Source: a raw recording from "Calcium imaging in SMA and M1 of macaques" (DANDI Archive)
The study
The authors image projection neurons in deep layers of the supplementary motor area (SMA) and primary motor cortex (M1) of four rhesus macaques, at rest or during arm reaching, to compare activity between conditions and test for synchrony and sequences.

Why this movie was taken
It is one of many recordings, from the rest (no task) condition in SMA of awake female macaque Q, 5 years old; no stimulus is given. AAV-delivered GCaMP6f, mainly in projection neurons, brightens as calcium rises with firing. A head-mounted one-photon miniscope views the tissue through an implanted gradient-index lens. Left: raw fluorescence, mostly out-of-focus glow. Right: same field as dF/F, diffuse background removed, above each pixel's 25th percentile in the clip, asinh scale 0 to +4.5%; fine speckle is noise, and tissue movement can outline vessels or steady spots. 200 frames, about 0.3 s apart, 0 to 59.64 s; each averages 3 raw frames (about 10 Hz), blurring fast changes. Excerpt placed around one randomly chosen event from the authors' table; 3 dropped camera frames were replaced by neighbours. Motion and bleaching uncorrected; scale not recorded; view may be rotated or mirrored.

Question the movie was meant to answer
Which neurons in this SMA field, if any, change in calcium at rest, when, and with what relation to one another?

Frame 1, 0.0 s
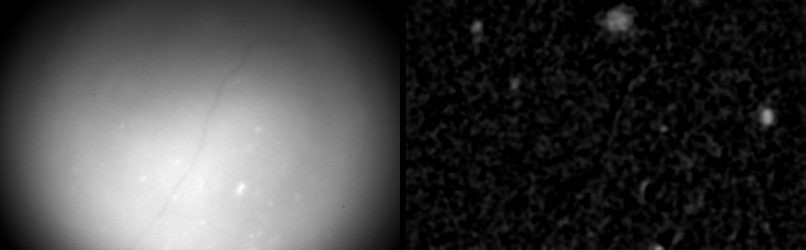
Deep-layer projection neurons of the supplementary motor area, which help prepare and sequence movement and send axons to targets such as M1, striatum and spinal cord, are being watched in a monkey at rest. When such a neuron fires, calcium enters through voltage-gated channels and binds GCaMP6f, which brightens quickly and fades over roughly a second, so each flash reports recent spiking, most reliably bursts. With no task or stimulus, the recording asks which cells fire spontaneously, and whether they do so together, in order or independently.

At the start, activity is sparse. One compact, soma-sized spot far to one side of the blood vessel is clearly above its own low baseline, probably a neuron already in a calcium transient. A broader, softer patch near the vessel's upper end is also raised, perhaps a cell out of focus or several overlapping processes, and a few fainter spots are less certain. Most of the field is at baseline. The brightest cell in the raw fluorescence leaves only a thin crescent in dF/F, and the vessel is faintly outlined, which suggests slight tissue movement rather than firing. A single frame cannot show whether the raised cells are rising, falling or coordinated.

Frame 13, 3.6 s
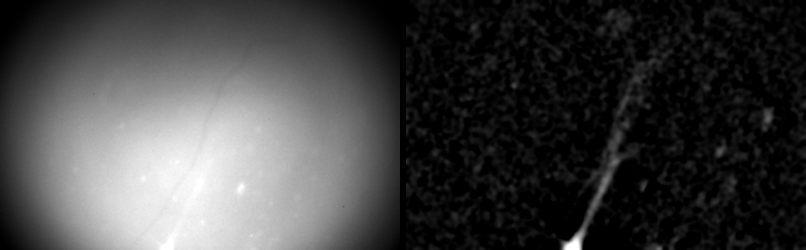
A projection neuron at the field's edge begins a large calcium transient, probably driven by a burst of spikes. Its soma is faintly raised at 2.4 s, clear by 3.0 s and saturating the dF/F scale by 3.6 s, bright enough to show in the raw fluorescence. A long, straight process lights up with it, tapering away from the soma and giving off a short side branch, which fits the apical dendrite of a deep-layer pyramidal cell. Back-propagating spikes, perhaps with dendritic calcium spikes, could open calcium channels along it; the sampling is too slow to show a direction of spread. The process runs beside the vessel, whose motion outline probably contributes to the upper part of the streak, especially at 2.4 to 3.0 s.

Meanwhile the compact cell far from the vessel and the soft patch fade over several seconds, slower than one brief GCaMP6f transient would, so some firing may have continued. A small spot between the dendrite and that cell emerges weakly. One such turnover does not establish a sequence.

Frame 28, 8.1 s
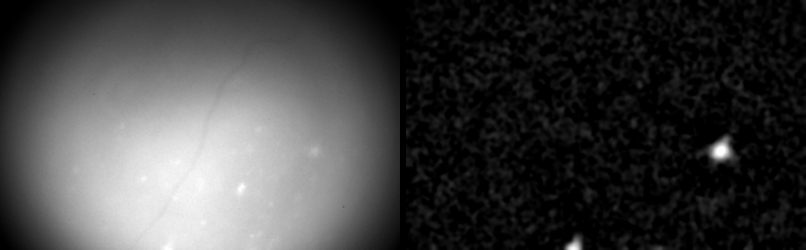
The small spot between the dendrite and the fading far cell proves to be an active neuron that fires in two episodes. Its soma brightens sharply by 4.2 s, partly decays through 6.0 to 6.6 s without reaching baseline, then climbs again to saturate dF/F at 8.1 s, now visible in raw fluorescence too. The second rise probably reflects a stronger or longer burst adding to residual calcium. Short tapering projections from the soma at 8.1 s are probably proximal dendrites.

The edge neuron is recovering: its dendrite stays bright at 4.2 s, dims by 5.1 s and is lost in noise by about 6.9 s, while its soma shrinks but remains bright. Dendrites of layer 5 cells in mouse visual cortex also clear their signal faster than somata [PMC6974354], though clipping hides the early somatic decay here. The upper streak fades too, but the tissue drifts back over the same seconds, so this fading cannot separate dendritic calcium from a vessel outline. The streak had roughly doubled at the neuron's onset with little change in tissue position, so calcium probably contributed.

The two neurons overlap near 4.2 s, but the second's larger transient comes as the first declines, so they are not consistently synchronous.

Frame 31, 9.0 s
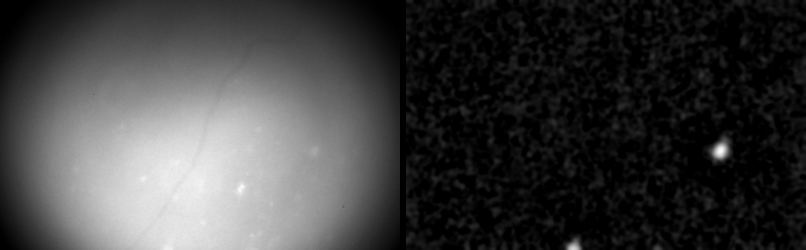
The twice-firing neuron is now clearing the calcium from its second burst, with no sign of a third. Its tapering proximal processes fade first: the fainter ones shrink into noise over 8.4 to 8.7 s, and the thickest is only a stub by 9.0 s, while the soma shrinks from a clipped blob to a compact bright spot. This again fits faster extrusion and buffering in thin dendrites, with their high surface-to-volume ratio. However, dim processes would also drop below the noise sooner even if everything decayed at the same rate.

The edge neuron dims only slightly and is still well above baseline more than 5 s after its onset. That is long for GCaMP6f after one brief burst, so it probably kept firing at a lower rate, although a very large calcium load could also clear slowly.

No other cell clearly joins. The two neurons are declining together, but shared decay after separate onsets is not evidence of synchronous firing.

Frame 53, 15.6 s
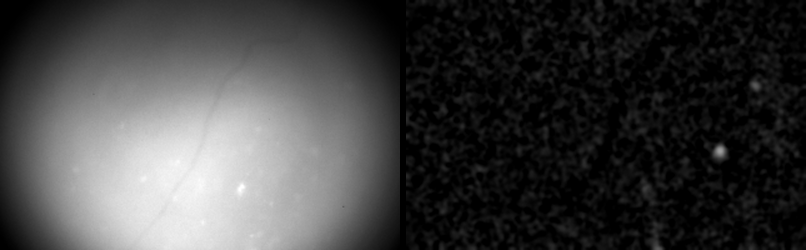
The twice-firing neuron stays active rather than simply clearing its calcium. Its soma dims by 10.2 s, recovers by 10.5 to 11.1 s, dips to a low near 12.9 s, rises again at 13.5 to 14.4 s and is weaker at 15.6 s. A plateau this long probably reflects repeated smaller bursts topping up residual calcium, so the earlier picture of plain decay was incomplete. The edge neuron recovers steadily, almost to baseline by 12.3 s and undetectable by 13.5 s, with no second burst.

Two weaker signals appear as it quiets. A compact spot farther from the vessel than the plateau neuron emerges from about 12.6 s and is clearest at 15.6 s. It is probably another soma, and it lies several cell widths from the cell active at the start, so it is a different neuron. Another spot at the same field edge strengthens at 13.5 to 14.4 s, then becomes a faint streak. The tissue scarcely moves as it rises, so a soma and dendrite cut by the edge is likelier than movement.

The edge spot and the plateau neuron's renewed rise begin within about 0.3 s of each other near 13.5 s, but one coincidence, with the other cells out of step, does not show a shared onset.

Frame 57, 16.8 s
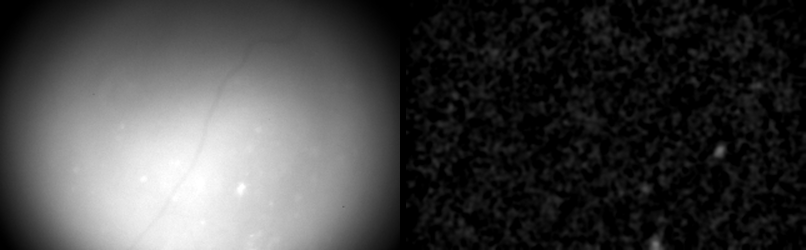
The weaker far cell is losing its calcium signal. Its soma dims from 15.6 to 16.2 s and is lost in noise at 16.5 s, a fall compatible with GCaMP6f clearing calcium after small transients. A trace is back at 16.8 s, so this neuron may still be firing weakly rather than having stopped. The plateau neuron declines much more gradually, its soma a little dimmer and smaller but still clearly raised at 16.8 s. Some continued low-rate firing probably slows its recovery, though no new burst is visible.

The edge spot nearly vanishes by 16.2 s, begins to return at 16.5 s and is compact and about twice as bright at 16.8 s. The tissue is almost still between these frames, and the brightest steady cell shows no matching rise. A brief burst in a neuron cut by the field edge is therefore likelier than movement, and it supports the earlier soma-and-dendrite reading, although a slight change of focus cannot be excluded. The other active cells do not brighten clearly with it, so it gives no evidence of synchronous firing.

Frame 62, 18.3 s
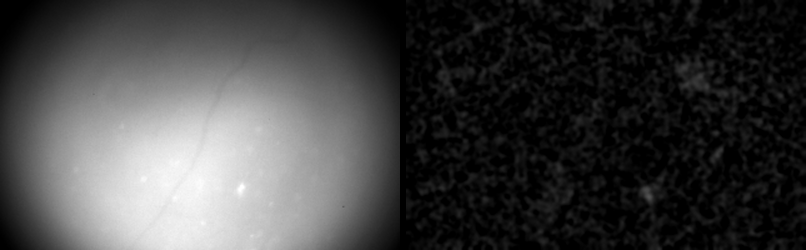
The plateau neuron is finally returning to rest, about 14 s after its first burst. Its soma is still distinct at 17.1 s, then drops to a faint remnant over 17.4 to 18.3 s, which suggests that the firing sustaining its calcium has largely stopped and extrusion is now winning. The weak far cell flickers up once more at 17.1 s and then fades too.

As they quiet, a broad, soft patch on the far cells' side of the vessel's upper end rises out of noise by 18.0 s and persists at 18.3 s. It lies well away from the patch active at the start, so it is a different source, and its blurred outline fits an out-of-focus neuron or overlapping processes better than one sharply focused soma.

The edge spot fades from 17.1 s and is nearly gone by 18.3 s, as expected if its short burst has ended, while the brightest steady cell strengthens at 18.0 s. That cell may be firing weakly, though a very bright soma is also the most sensitive to slight movement. The patch and this cell rise at about the same time, but one weak coincidence does not show coordination.

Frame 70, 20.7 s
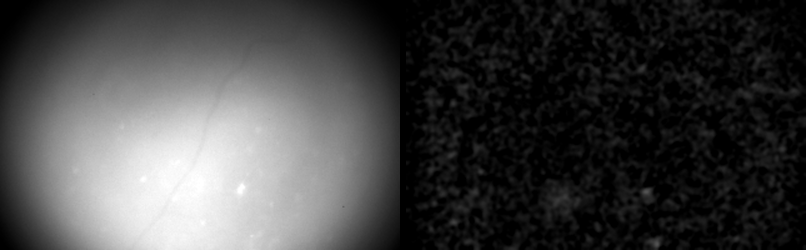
The network falls to its quietest state so far, with no neuron starting a strong, sustained transient. The former plateau neuron loses its last remnant after 18.3 s and stays at baseline, so its long episode is over. The soft patch toward the vessel's upper end is weaker at 18.6 s and gone by 19.2 s. This brief rise fits a weak, out-of-focus transient better than sustained firing.

A different diffuse patch, beside the lower vessel, strengthens slowly from a faint trace and persists through 20.7 s. It could be a deeper neuron or neuropil becoming active, but incomplete removal of background glow is also possible.

The brightest steady cell flickers rather than following a clean rise and decay: it weakens at 19.2 s, broadens at 19.5 s, peaks at 19.8 s, then dims. Its signal tracks slow tissue drift, which is near an extreme here, so slight movement is more likely than the weak firing suggested earlier. The edge spot behaves differently. It jumps from baseline at 20.4 s without any sudden tissue shift and has lost about a third of its signal by 20.7 s, which fits another short burst in a neuron cut by the field edge.

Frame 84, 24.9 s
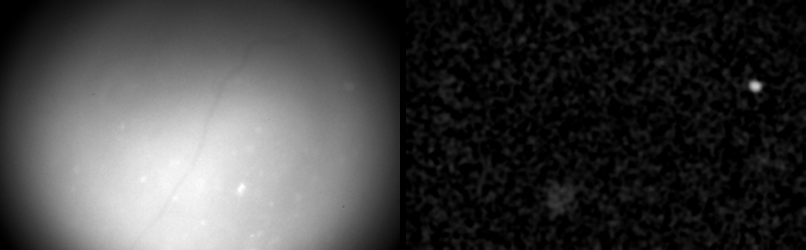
A projection neuron far from the vessel, level with its upper part, breaks the quiet with a clear calcium transient, probably a spike burst. Its soma is undetectable at 23.4 s, distinct at 24.3 s and brighter and rounder at 24.9 s, when it also shows faintly in raw fluorescence. It sits exactly where the weak far spot appeared around 15.6 s, so the same cell is probably firing again, now much more strongly. The signal is still rising, so calcium entry probably outpaces clearance; no dendrite is resolved.

Before that, a thin, gently curved process appears weakly at 22.2 s, is crisp at 22.8 s and fades by 24.3 s. It runs roughly parallel to the vessel but apart from it, and enters from the field edge beside the edge neuron rather than at its soma, so it is probably the dendrite of another neuron whose soma lies out of view. No matching soma lights up. The brightest steady cell also flickers at 22.2 s, but the process outlasts that flicker and does not follow a vessel, which favours calcium.

The patch beside the lower vessel persists for several seconds without a sharp peak, favouring sustained out-of-focus activity or residual background over one brief transient. These staggered signals give no evidence of synchrony.

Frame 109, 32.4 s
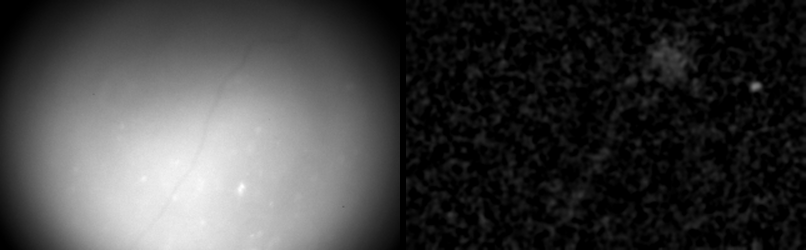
A second projection neuron, across the vessel from the far cell, fires a shorter-lived transient. Absent at 24.9 s, its soma appears at 25.5 s and is bright by 26.1 s, along with a thin, straight process, probably its apical dendrite. The process is lost by 27.3 s and the soma is only faint by 28.8 s, as expected if firing was brief and the dendrite cleared calcium first. The far cell, which began about 1.5 s earlier, dims unevenly, with small recoveries near 28.8 and 31.8 s, and is still raised at 32.4 s, so further spikes probably topped it up. The two transients overlap but differ in onset and duration, which is too little to show coordination.

A diffuse patch beyond the vessel's upper end rises from about 25.5 s and fades by 30.0 s. It lies where the patch active at 0 s was, so the same out-of-focus neuron or neuropil is probably active again. Another, beside that end, emerges at 31.2 s and strengthens at 32.4 s, although the vessel is also faintly outlined then, so movement may contribute. The lower-vessel patch slowly fades, which argues against a constant background residue.

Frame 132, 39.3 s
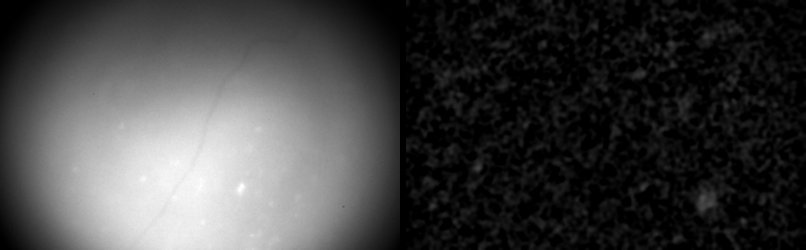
A third projection neuron, also far from the vessel but level with its lower part, fires a short episode of two bursts. Its soma is undetectable at 33.6 s, bright by 34.5 to 34.8 s with a stubby projection that is probably a proximal dendrite, dimmer at 35.4 s, then brighter again at 35.7 s before it is nearly lost by 36.9 s. The partial decay and renewed rise about 1.2 s later fit a second burst arriving before GCaMP6f had cleared the first. The upper far cell stays nearly steady through 34.8 s, then fades with a small recovery near 36.6 s and is gone by about 38.4 s. An episode of about 14 s again suggests continued spiking that then stopped. The two cells fade together but began about 10 s apart, so they do not share an onset.

The patch beside the vessel's upper end declines smoothly and is lost by about 36.9 s, outlasting the faint vessel outline. This favours out-of-focus activity over the movement suggested earlier. By 38.7 s another soft patch has appeared between the third neuron and the vessel, probably a defocused cell or neuropil. A weak spot across the vessel coincides with a steady bright cell, so movement could explain it.

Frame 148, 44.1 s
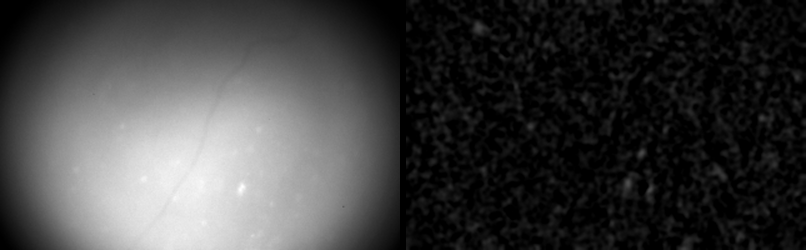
A long, thin process between the lower vessel and the brightest steady cell undergoes a brief calcium rise. It is probably an apical dendrite invaded by back-propagating spikes. Absent at 41.7 s, it appears at 42.0 s, is crisp from the field edge inward at 42.6 s, fainter and shorter by 43.2 s, and reduced to two faint spots along its path by 44.1 s. This decay fits one short episode, with local swellings or branch points perhaps staying visible longest. It follows the same course as the process that lit at 22.2 to 24 s, so one neuron has probably fired twice. It runs apart from the edge neuron's dendrite, and no soma lights up, so its parent probably lies outside the field or focus. In mouse visual cortex almost all tuft events in layer 5 cells came with a somatic event [PMC6974354], which makes an unseen soma likelier than a purely local signal. It also runs apart from the vessel, so a shifting vessel outline is unlikely to explain it; a third spot, on the brightest steady cell, could be movement.

Across the vessel, near the upper corner, a compact spot clear from 40.2 s persists weakly through 44.1 s. It lies where a spot was raised at 0 s, so it is probably a neuron active again at a low rate. The patch between the third neuron and the vessel fades by 41.7 s, before the dendrite activates. No shared onset emerges.

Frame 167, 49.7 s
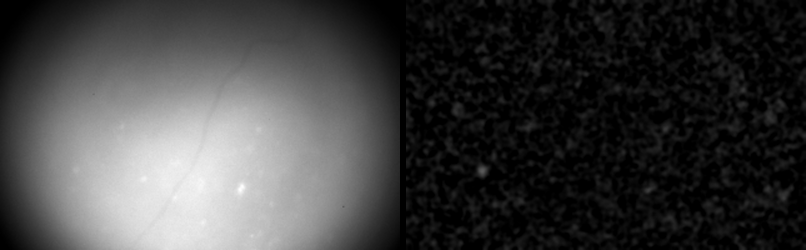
A projection neuron far from the vessel, on the brightest steady cell's side and level with the vessel's middle, fires a modest, short transient. It is undetectable at 45.6 s, appears at 45.9 s, peaks at 46.2 s and has lost much of its signal by 47.1 s, probably after a small burst. Its position and shape closely match the far cell that was already raised at 0 s, so it is probably that neuron firing again. A broader, softer glow at the same place at 48.6 to 48.9 s is mostly gone by 49.7 s, so a defocused neighbour or surrounding processes may have been briefly active too. Another diffuse patch, toward the upper vessel, peaks at 48.3 s and then weakens.

The former plateau neuron and the edge spot also rise weakly, both at 47.4 s. They nearly coincided once before, near 13.5 s, but each has fired without the other, so this is not convincing coordination.

Across the vessel, a steadily bright cell climbs through 45.9 s and is clear from 47.7 s to 49.7 s. It stays raised while the tissue drifts back, which favours weak firing over movement. The upper-corner neuron sinks into noise after about 47 s, and the dendrite's last spots are lost.

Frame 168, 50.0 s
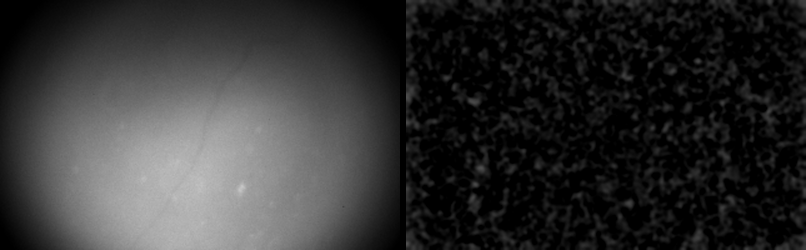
No neuron starts a transient here. Tissue glow and every steadily bright soma dim together within 0.3 s, while the cells and vessel stay in place. Calcium leaving neurons could not do this: GCaMP6f fades over hundreds of milliseconds, and only in cells that had been active. A blood-volume change would be slower and less uniform. The likelier cause is a brief drop in excitation light or exposure, so the dimming does not show the network falling silent.

The steady cell across the vessel, raised since 48.0 s, sinks to a faint trace in dF/F. Its firing may have stopped, but the noise is coarser and other steady somata also lose contrast, so this single frame cannot separate calcium clearance from lost signal. The faint patches in dF/F are no stronger than the surrounding speckle and do not count as new activity. Whether that cell is still raised when the light recovers would be the better test.

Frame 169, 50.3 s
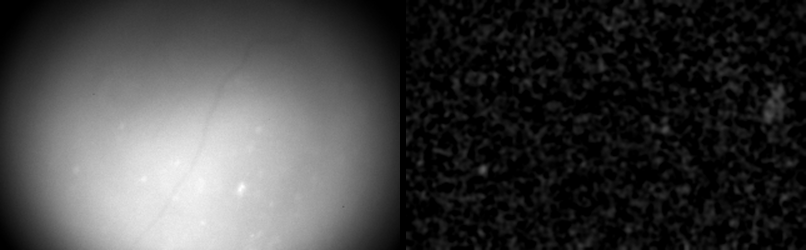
The dimming was a brief loss of light, not silence in the network: tissue glow and all steady somata regain their brightness together within 0.3 s, with the cells and vessel still in place. No calcium or blood-flow process would restore every cell and the background at once.

The steady cell across the vessel passes the test set earlier. Its soma is again compact and clearly raised in dF/F, so its calcium probably stayed up through the dip, sustained by low-rate firing, and its apparent fall at 50.0 s was mostly lost signal. Slight movement of a bright soma remains possible.

Far from the vessel on the opposite side, near the field edge, a broad, soft patch stands above the noise. It could be a defocused neuron or neuropil becoming active, but the dim frame hides its onset, and uneven recovery of light at the edge could contribute. The two signals being visible together therefore does not show a shared onset.

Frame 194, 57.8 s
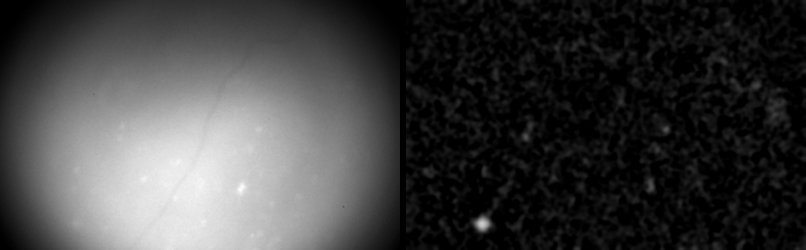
Two neurons seen earlier fire again. The upper far neuron rises first, from 55.7 s, and is clearly raised at 56.0 to 56.3 s before fading partway. The neuron across the vessel, near the lower field edge, follows with a strong transient, probably from a spike burst: its soma is at baseline at 55.7 s, distinct at 56.3 s and bright at 56.6 s with a long, thin process and a short side branch. Soma and process lie exactly where they lit at 26 s, so this is the same neuron and probably its apical dendrite. By 57.8 s most of the dendrite is lost while the soma stays bright, again fitting faster dendritic clearance. A spot remains near the process's far end.

The far neuron also led at 24 s, then by about 1.5 s and now by about 0.3 to 0.6 s. Two such orderings with different lags are suggestive at most, and among this many sources could arise by chance. A soft patch toward the upper vessel also rises at 56.0 to 56.6 s.

The soft patch far from the vessel peaks around 51.5 to 52.7 s and fades gradually through 57.8 s, outlasting the light dip. This favours a defocused neuron or neuropil over uneven light recovery. A weaker patch toward the lower field peaks briefly at 52.7 s. The steady cell above the lower neuron declines unevenly, with no step when that neuron fires.

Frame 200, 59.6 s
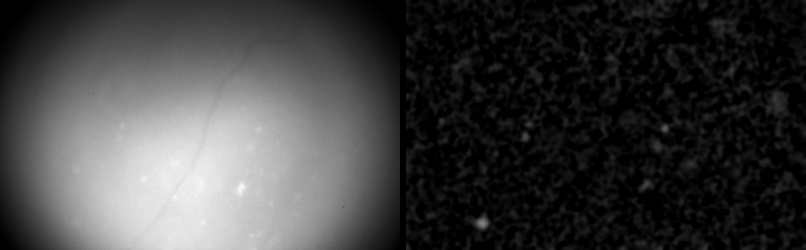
The neuron near the lower field edge is clearing calcium after its burst, without a second rise. Its soma shrinks and dims steadily from 57.8 s but is still clearly raised at 59.6 s, about 3 s after it was first seen bright. That is slow for one brief GCaMP6f transient, so a large calcium load or some continued spiking probably prolongs it. The upper far neuron, which rose just before it, fades to baseline by the end, as does the signal of the steady cell above the lower neuron.

The spot near the dendrite's far end outlasts the dendrite and resolves into two points. The nearer one rose with this neuron's soma both at 26 s and now, so it is probably part of the dendrite, such as a swelling or branch point. The other lies on a clearly steady soma and does not follow the neuron. Another steady soma, on the brightest cell's side of the vessel, strengthens toward the end, so weak firing and slight movement or refocusing remain hard to separate. The soft patch far from the vessel lingers faintly.

Over the minute, about six neurons fired in staggered, sometimes overlapping episodes lasting about 2 to 14 s, several of them more than once. Onsets showed no convincing synchrony, and the one repeated order, upper far neuron before lower-edge neuron, rests on only two events.

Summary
Deep SMA projection neurons fire spontaneously at rest. Spikes admit calcium, GCaMP6f brightens, and calcium clearance returns each cell to baseline. One far cell and a soft patch were already raised at 0 s. An edge neuron and its dendrite lit up by 3.6 s and recovered by about 13.5 s. A second neuron peaked near 4.2 and 8.1 s, then held a plateau until about 18 s, probably through repeated bursts. After a quiet spell around 20 s, the upper far neuron, weakly active from about 12.6 s, fired strongly from 24.0 s and stayed raised for about 14 s. The neuron near the lower field edge fired at about 26 s, another fired two bursts at 34.5 and 35.7 s, and the first far cell probably fired again at 46.2 s. The upper far and lower-edge neurons both fired again at about 56 s. Dendrites usually faded before their somata. One thin process lit twice without a visible soma (22.8 and 42.6 s). Soft patches, probably defocused neurons or neuropil, came and went over seconds. The dip at 50.0 s was lost light, not silence.

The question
Partly answered. About six neurons show convincing calcium changes: the far cell (0 and 46.2 s), the edge neuron (3.6 s), the plateau neuron (4.2 to 18 s), the upper far neuron (about 13, 24 and 56 s), the lower-edge neuron (26 and 56.6 s) and the cell at 34.5 s. A spot at the field edge with brief rises near 13.5, 16.8, 20.4 and 47.4 s is probably another, and an upper-corner spot (0 and about 42 s) perhaps one more. Some transients overlap, but onsets coincide no more often than when each source's timing is randomly shifted, so activity looks staggered rather than synchronous. The upper far neuron led the lower-edge neuron at both of the latter's events, by about 1.5 s and then 0.3 to 0.6 s. One such repeated pair is not more than random timing can give. One minute with few events cannot exclude weak coordination or rare sequences, and 0.3 s sampling cannot order near-simultaneous spikes. Weak signals on steady bright somata remain ambiguous between firing and movement or refocusing, and defocused patches cannot be assigned to single cells.

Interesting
1. The same few cells recur. The lower-edge neuron lit the same soma and dendrite at 26 and 56.6 s, and the upper far neuron was active three times at one location, distinct from the cell active at 0 s. Confidence in identity is high for the lower-edge neuron, fairly high for the upper far neuron and moderate for the far cell. The order of the first two deserves a test with motion-corrected traces over the whole session, where many more events could separate a sequence from chance.

2. Long and short episodes coexist: roughly 14 s in two neurons, but about 3 s, with two bursts, in the cell active near 35 s. Renewed rises within the long episodes favour repeated firing, but differences in calcium load, buffering or indicator level may add to it. The difference is clear, its cause is not. Simultaneous electrophysiology, or spike inference calibrated per cell, could separate these.

3. One process lit without a visible soma at 22.8 and 42.6 s. It probably belongs to a neuron outside the field or focus, since in mouse visual cortex only about 1.4% of layer 5 apical-tuft events lacked a somatic one [PMC6974354]. Confidence in dendritic activity is fairly high, and low for a local origin. Volumetric two-photon imaging of soma and dendrite together would test it.

